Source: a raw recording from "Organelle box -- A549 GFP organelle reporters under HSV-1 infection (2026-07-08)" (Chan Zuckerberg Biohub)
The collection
Live A549 human lung adenocarcinoma cells, each well carrying one GFP-tagged organelle marker, were left uninfected or given mCherry-tagged herpes simplex virus 1 (HSV-1) at MOI 3 and filmed on a spinning-disk confocal. For this marker there are 21 infected fields (wells B5, C5) and 14 uninfected fields (wells A5, D5).

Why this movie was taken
It is one infected field of many, not chosen for what it shows. Top left: GFP-tagged ATP1B3, a plasma membrane marker, as a maximum projection that may not span the cells' whole depth. Top right: label-free phase, one plane. Bottom left: the virus's mCherry, which fills infected cells, one plane. Bottom right: Hoechst (DNA), one plane. There are 7 frames, at 0, 3, 6, 9, 12, 15 and 18 h after virus was added; 0.351 µm per pixel. Cells can move, divide or detach unseen between frames. Fluorescence is reduced in size and shown at gamma 0.7 with fixed contrast; the brightest parts can saturate. Bleaching, drift and focus are not corrected. Fields of one well may overlap and are not independent replicates.

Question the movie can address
Do the ATP1B3 signal, cell shape, viral mCherry and nuclei change over 18 h after virus is added, and if so when and in which cells?

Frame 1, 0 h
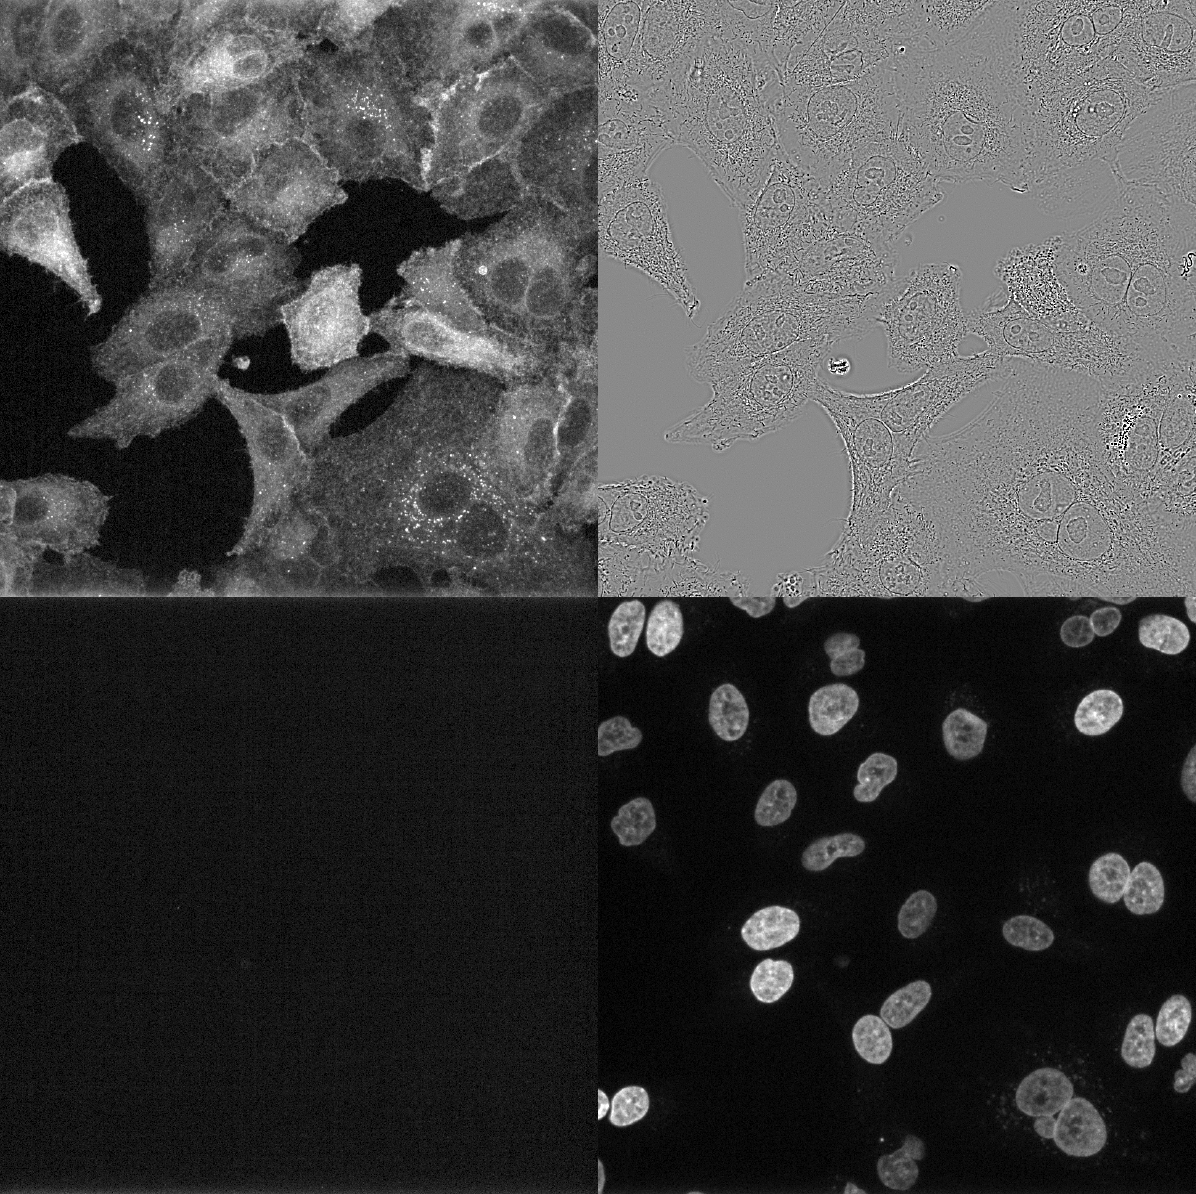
These A549 lung carcinoma cells maintain their sodium and potassium gradients with the Na⁺/K⁺-ATPase. ATP1B3 is one of its β subunits, which in other work helps the catalytic α subunit fold, leave the ER and reach the plasma membrane. Here GFP-ATP1B3 covers the spread cell surfaces and brightens along some edges and cell contacts, where membrane is ruffled or seen edge-on. It also marks puncta around several nuclei, most clearly in the very large binucleate cell, probably endosomes, lysosomes or secretory carriers. Expression differs widely between neighbours.

HSV-1 fuses with the host membrane and sends its capsid to the nucleus, where viral genes are expressed in a cascade. From other work, it then suppresses host protein synthesis, remodels chromatin and the cytoskeleton, and often rounds cells up. The experiment asks whether the membrane marker, cell shape and nuclei change as viral mCherry accumulates.

At 0 h no cell has detectable mCherry, as expected before viral gene expression; this cannot tell us which cells have taken up virus. The cells form a flat, incomplete sheet with open gaps and thin protrusions. Their nuclei are mostly smooth ovals with textured DNA and clear nucleoli, though a few are lobed or paired, a baseline irregularity that predates any viral effect.

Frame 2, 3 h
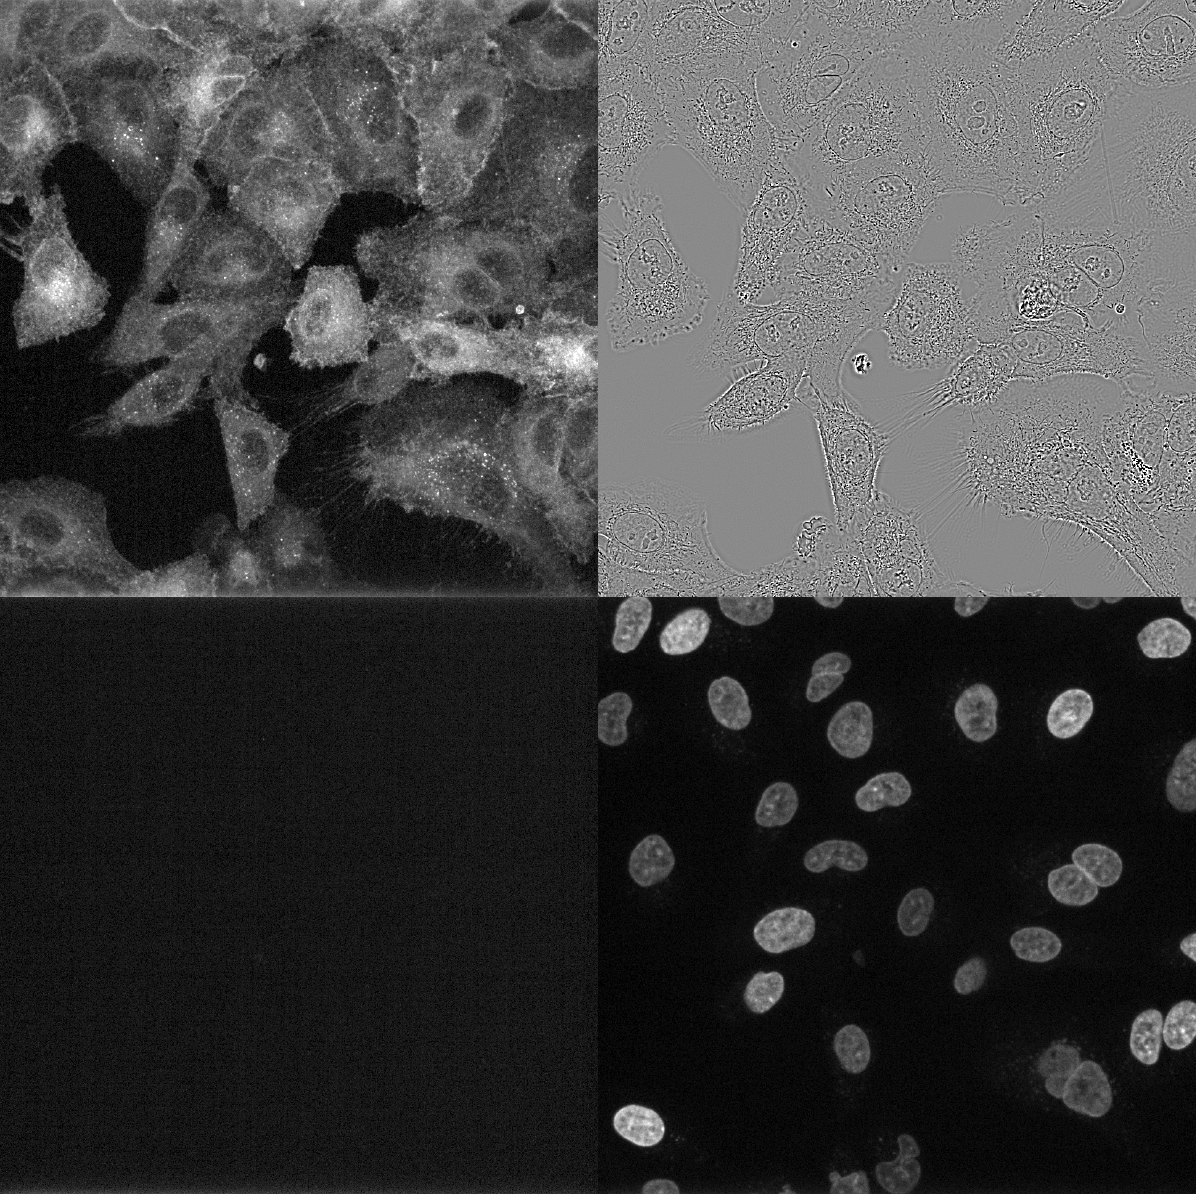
The cells are reshaping and pulling apart in places, but none has yet built up detectable viral mCherry. The very large binucleate cell has withdrawn its margin from neighbours it overlapped or touched at 0 h. It leaves a fan of thin, ATP1B3-positive fibres across the newly opened gap, so these are membrane-covered. They are probably retraction fibres, still held at old adhesion sites while actomyosin contracts the cell body. The slender cell that bridged to its neighbours has shortened and trails similar fibres, whereas the tapered cell at the left gap has broadened and moved into open space.

Retraction beside spreading fits ordinary A549 migration, and the covered area stays near 85%. Two uninfected fields also rearrange over these 3 h, but their cells advance into the gaps (cover rises from 92 to 95% and from 89 to 94%) without such a wide fan of fibres. An early response to virus is therefore possible but not shown.

ATP1B3 still covers cell surfaces, and puncta persist around the large cell's nuclei. Some bright edges have softened, probably as ruffles and contacts rearranged. Nuclei keep their shapes and textured DNA, with no consistent sign of viral chromatin remodelling.

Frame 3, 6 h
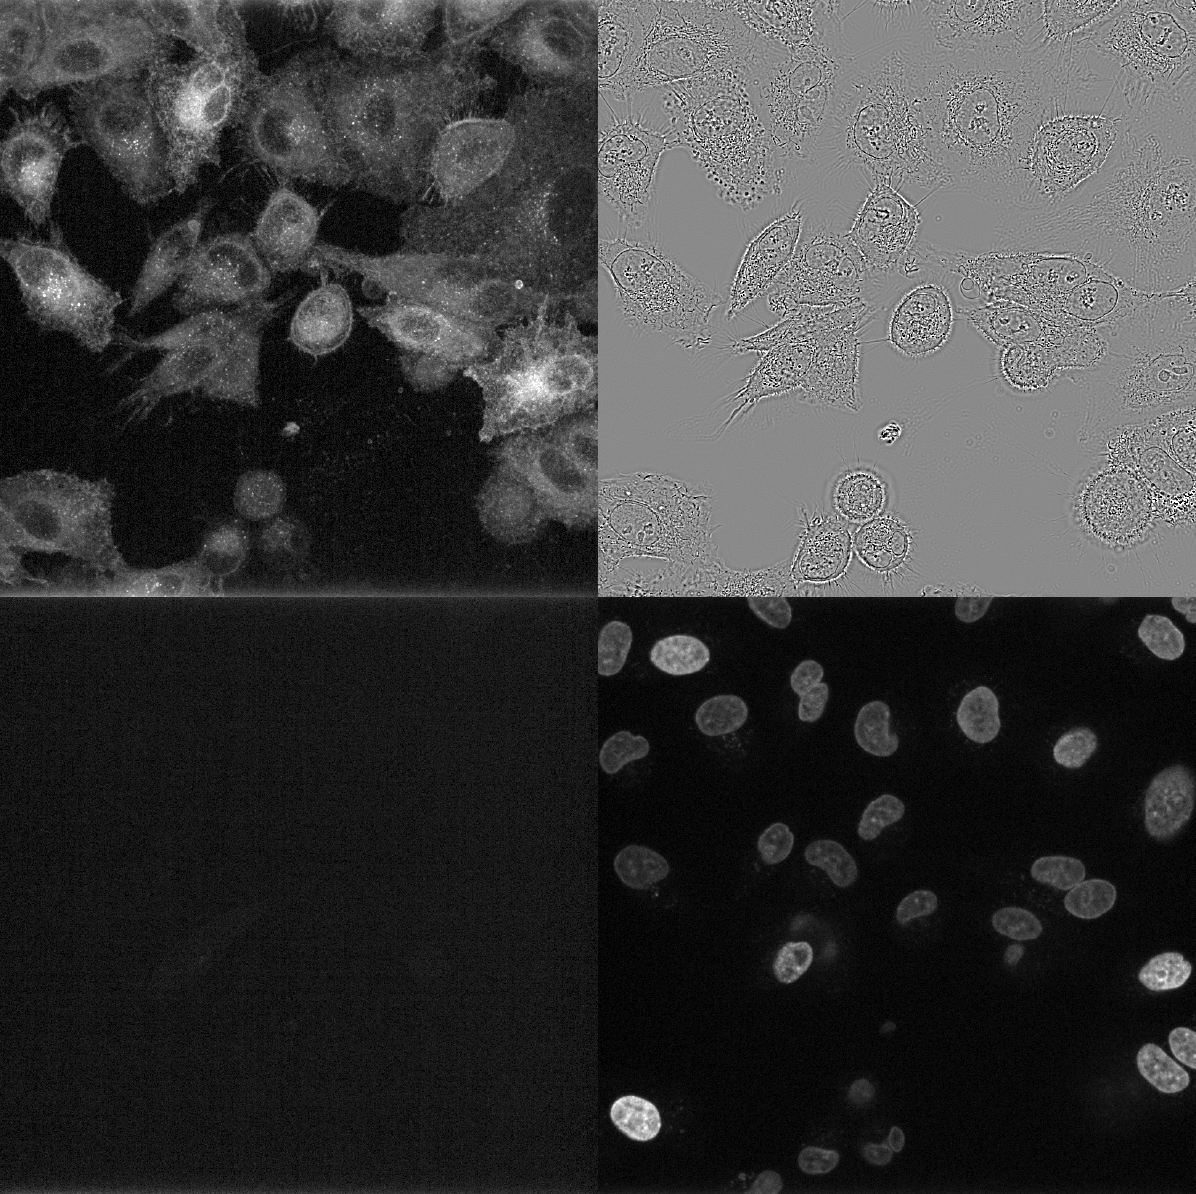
The sheet is now coming apart as many cells lose adhesion and contract, which fits an early HSV-1 cytopathic effect better than ordinary migration. Covered area falls from about 86 to 72%, while two uninfected fields close their gaps to 97–98% cover and stay flat. The bright polygonal cell has become a compact oval with an ATP1B3-rich rim, and three round cells sit below the widened gap. The very large binucleate cell has left its territory, probably becoming the round cell at the right of the gap; ATP1B3-positive specks there are probably membrane torn from its fibres. The oval cell's nucleus is uncondensed, arguing against mitotic rounding. Other cells stay spread and ruffled.

Two cells show mCherry barely above background: a spiky, retracting cell left of centre and a small round cell tucked under a spread neighbour to the right. Most rounded cells show none, so shape change precedes detectable reporter, perhaps because viral proteins act before mCherry accumulates. The flat uninfected sheets argue against stress from imaging alone, though not against an effect of the inoculum itself.

ATP1B3 persists on surfaces and in puncta. The nucleus within the spiky cell's faint mCherry has a dark central hole, either early chromatin displacement or a large nucleolus; dim nuclei in round cells may lie out of focus.

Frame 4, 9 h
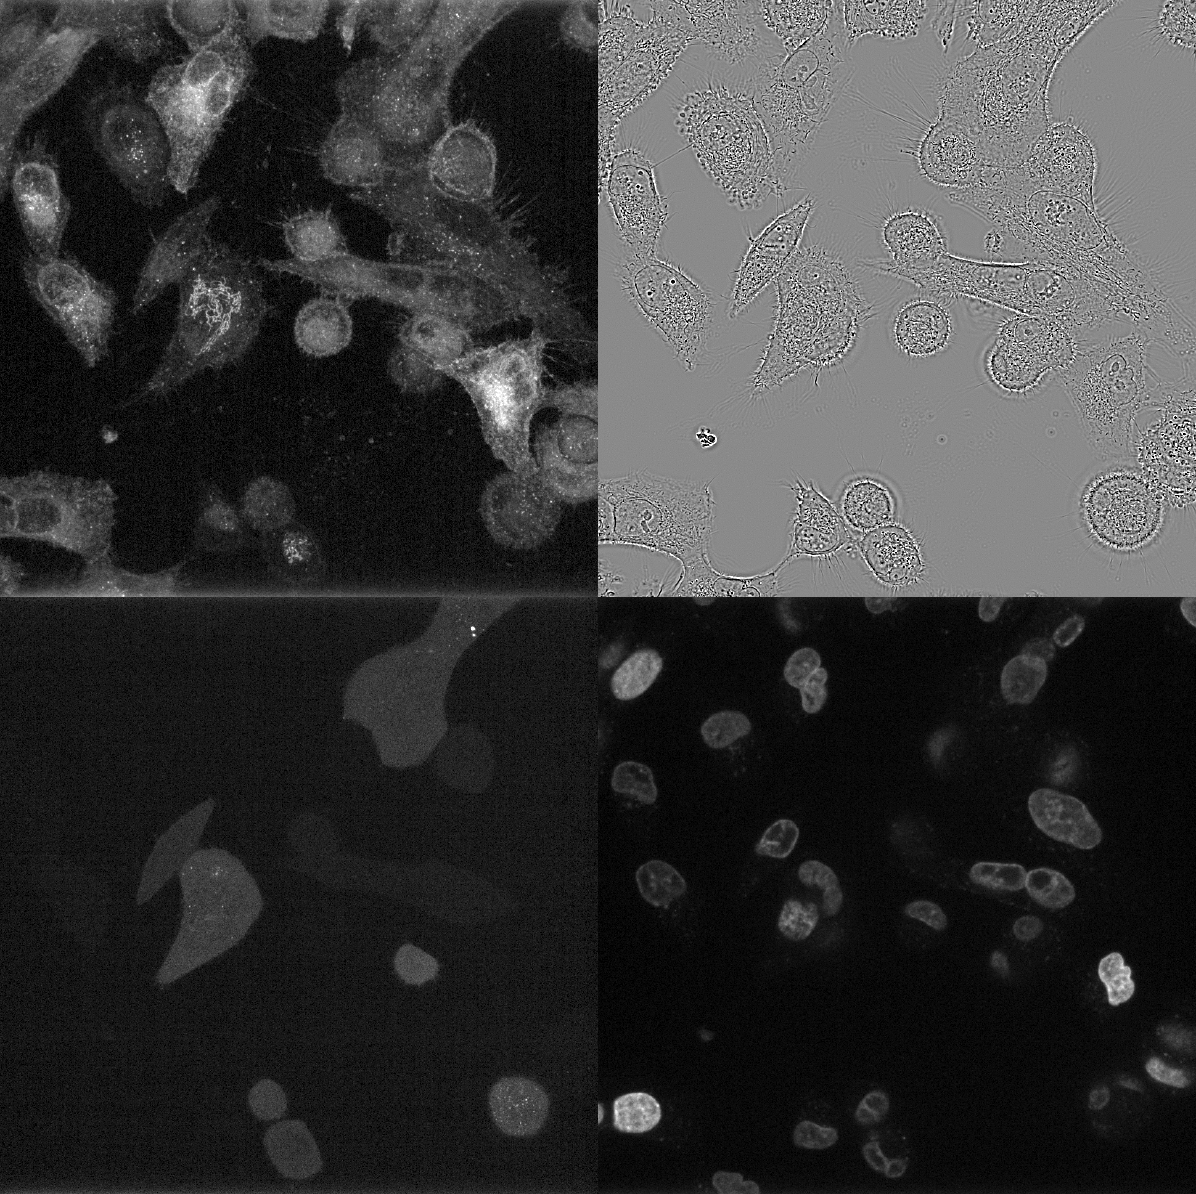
HSV-1 gene expression has now become plainly visible: mCherry fills the spindle-shaped cell, the broad tapered cell beside it, a large spread cell at the upper margin and several rounded cells, while others remain faint or undetectable. Infection is therefore progressing asynchronously. Rounding and reporter level do not match closely: the upper cell is spread and positive, while the former polygonal cell is round but has no clear mCherry.

In the tapered cell, scattered ATP1B3 puncta have given way to a convoluted ribbon network beside the nuclei; a lower, positive round cell has a compact version. These look like Golgi or tubular endosomes, probably because infection slows or redirects membrane traffic. Two nuclei share the tapered cell's continuous mCherry outline, so it may be two fused or overlapping cells.

Several nuclei in positive cells now show DNA at the rim around darker interiors, consistent with viral replication compartments displacing host chromatin. One cell of the lower trio has partly re-spread without detectable mCherry, so some of the rounding at 6 h was probably reversible.

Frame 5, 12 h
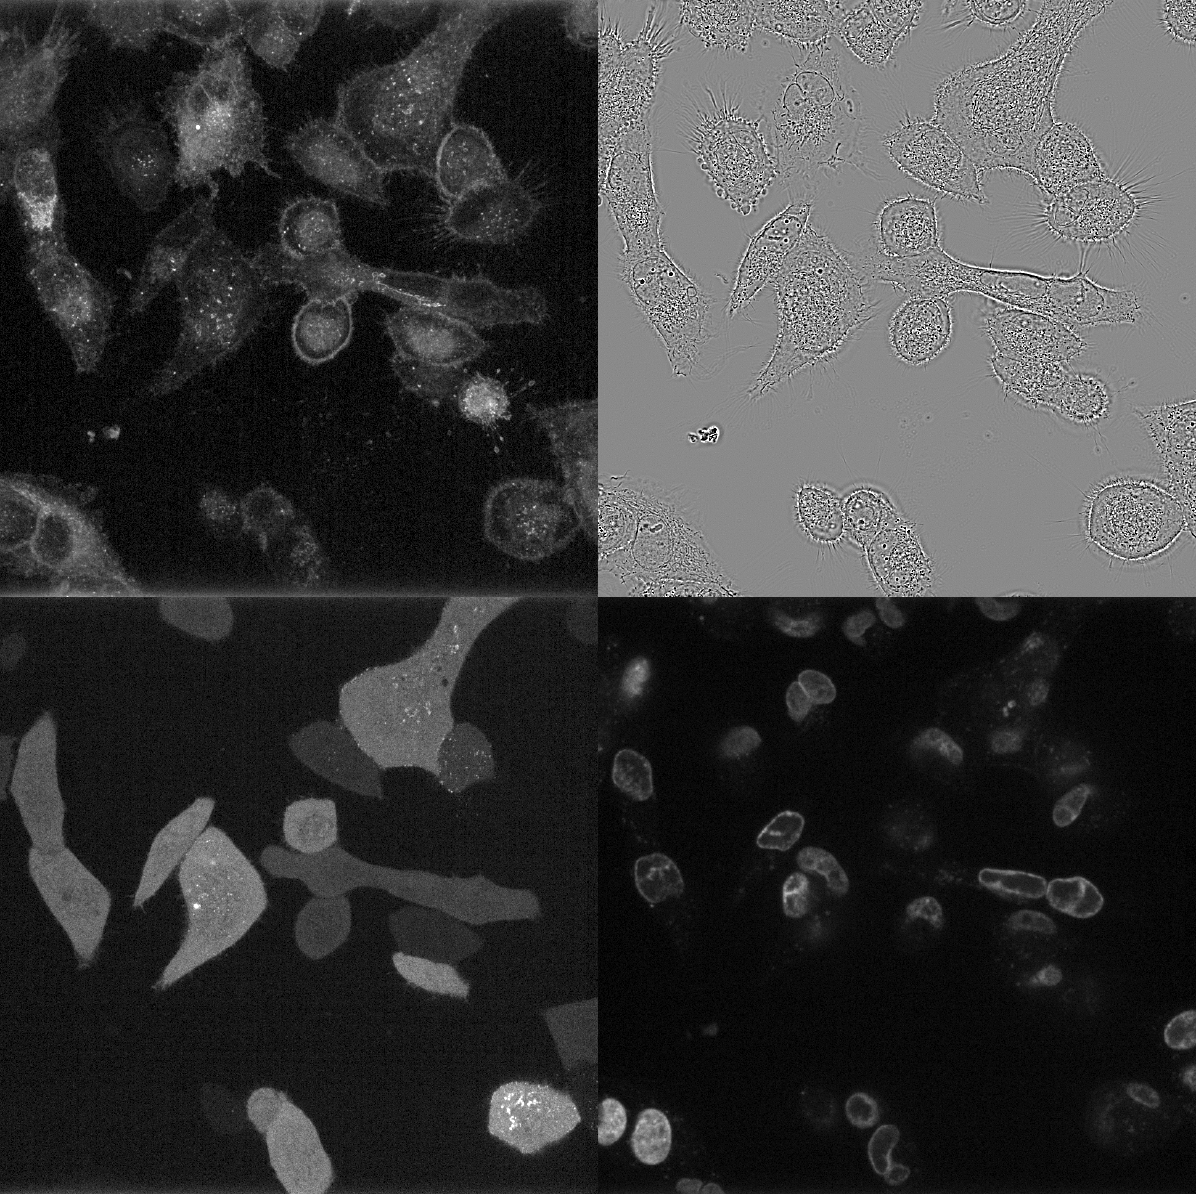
HSV-1 gene expression has accelerated and spread to more cells. mCherry roughly triples or more in the spindle, tapered and upper cells. It rises from a bare trace to clear signal in the left-edge pair, in the long bridging cell and, most steeply, in the round cell just above it. The former polygonal cell, round since 6 h, is now clearly positive, strengthening the case that rounding can precede reporter. The mCherry specks in the upper and lower-right cells have grown into bright clumps, perhaps in lysosomes or viral assemblies.

The tapered cell's ATP1B3 ribbons have broken into scattered puncta, as has the compact network in the lower trio. This fits the Golgi fragmentation and dispersal reported in HSV-1-infected epithelial lines (cited in PMC5572415), although ATP1B3 alone cannot identify the compartment.

Positive cells such as the bridging and spindle cells show sharper DNA rims, consistent with expanding replication compartments, whereas the negative lower-left cell keeps textured nuclei. Two spread cells now contract without detectable mCherry: the one at right, onto retraction fibres, and the very bright ATP1B3 cell below it, which becomes a compact ball. Conversely, a round cell beside the upper cell has re-spread despite weak mCherry.

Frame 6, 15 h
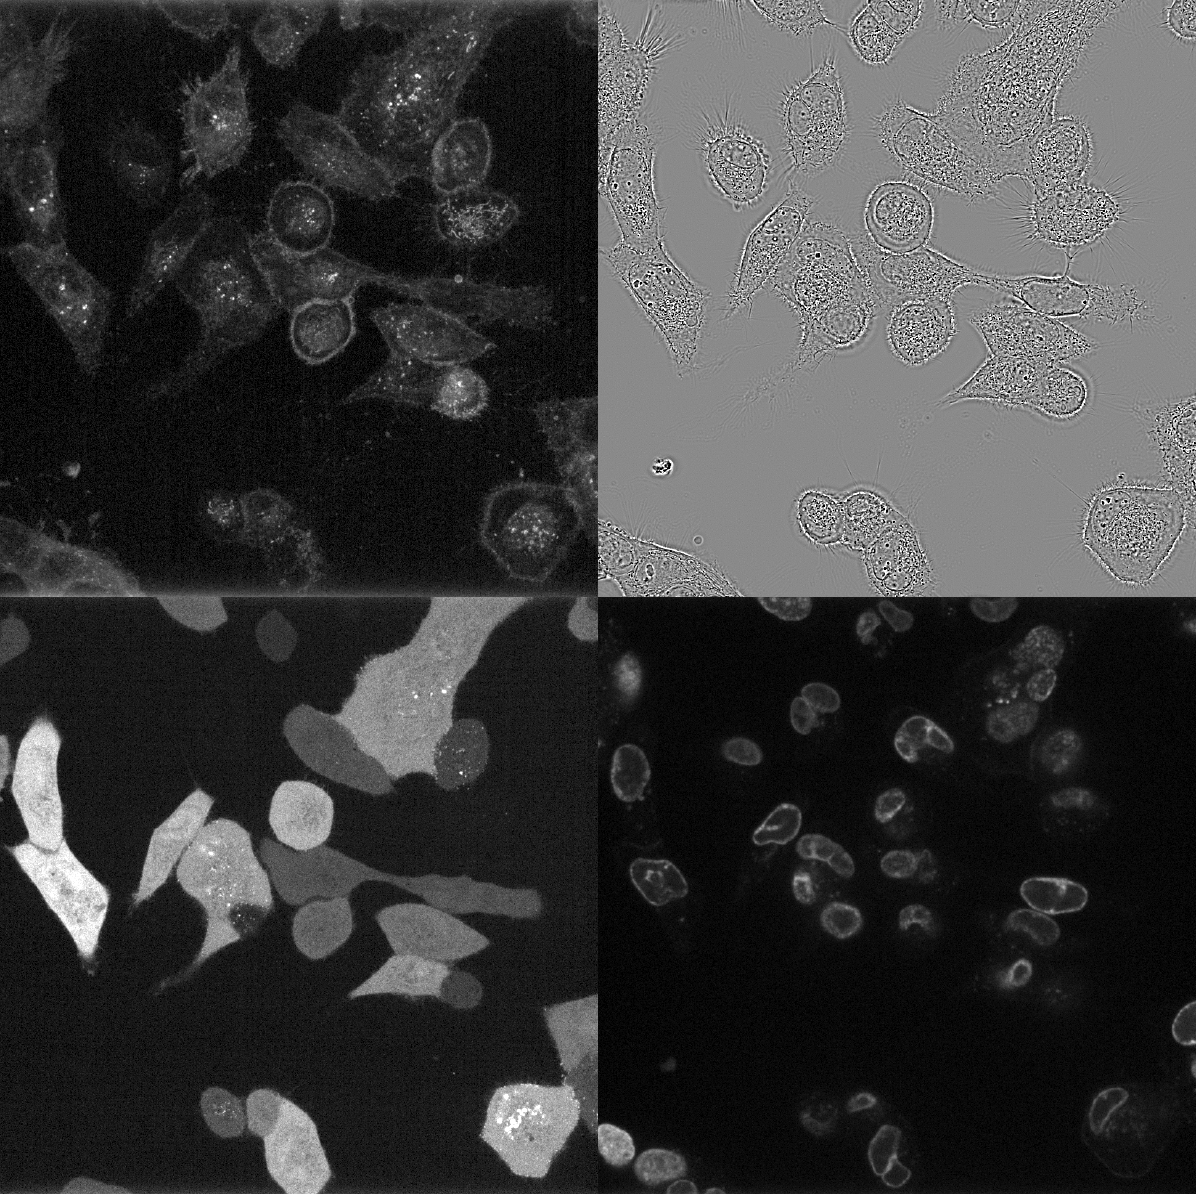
Viral reporter expression is still climbing, but unevenly. The two left-edge cells gain mCherry about fourfold and now outshine the spindle, tapered and upper cells. Those earlier starters are not yet flat: they still rise by roughly half, adding almost as much signal as in the previous interval. The oval cell under the bridging cell brightens about fivefold, and the leftmost cell of the bottom cluster goes from faint to clearly positive. The weakly positive, re-spread cell beside the upper cell now has DNA rims around dark interiors, so suspected replication compartments do not require high mCherry.

Cell shape remains a poor guide to reporter. Two upper-left cells contract without detectable mCherry, one onto spiky fibres, and the negative lower-left cell withdraws, leaving ATP1B3-positive membrane remnants. The bright ATP1B3 cell that balled up before showing any mCherry now has it, so some reporter-negative rounded cells are simply late. A mCherry-dim round cell with its own nucleus indents or overlaps the tapered cell; engulfment cannot be resolved.

ATP1B3 disperses from the upper left-edge cell's perinuclear cluster, while larger puncta accumulate in the upper cell, probably in endosomes or lysosomes. The rounded right-hand cell, whose mCherry is at the detection limit, gains a ribbon network. Such networks therefore do not need strong reporter expression, but this cell may still be infected, and Golgi, endosomes or folded surface membrane all remain possible.

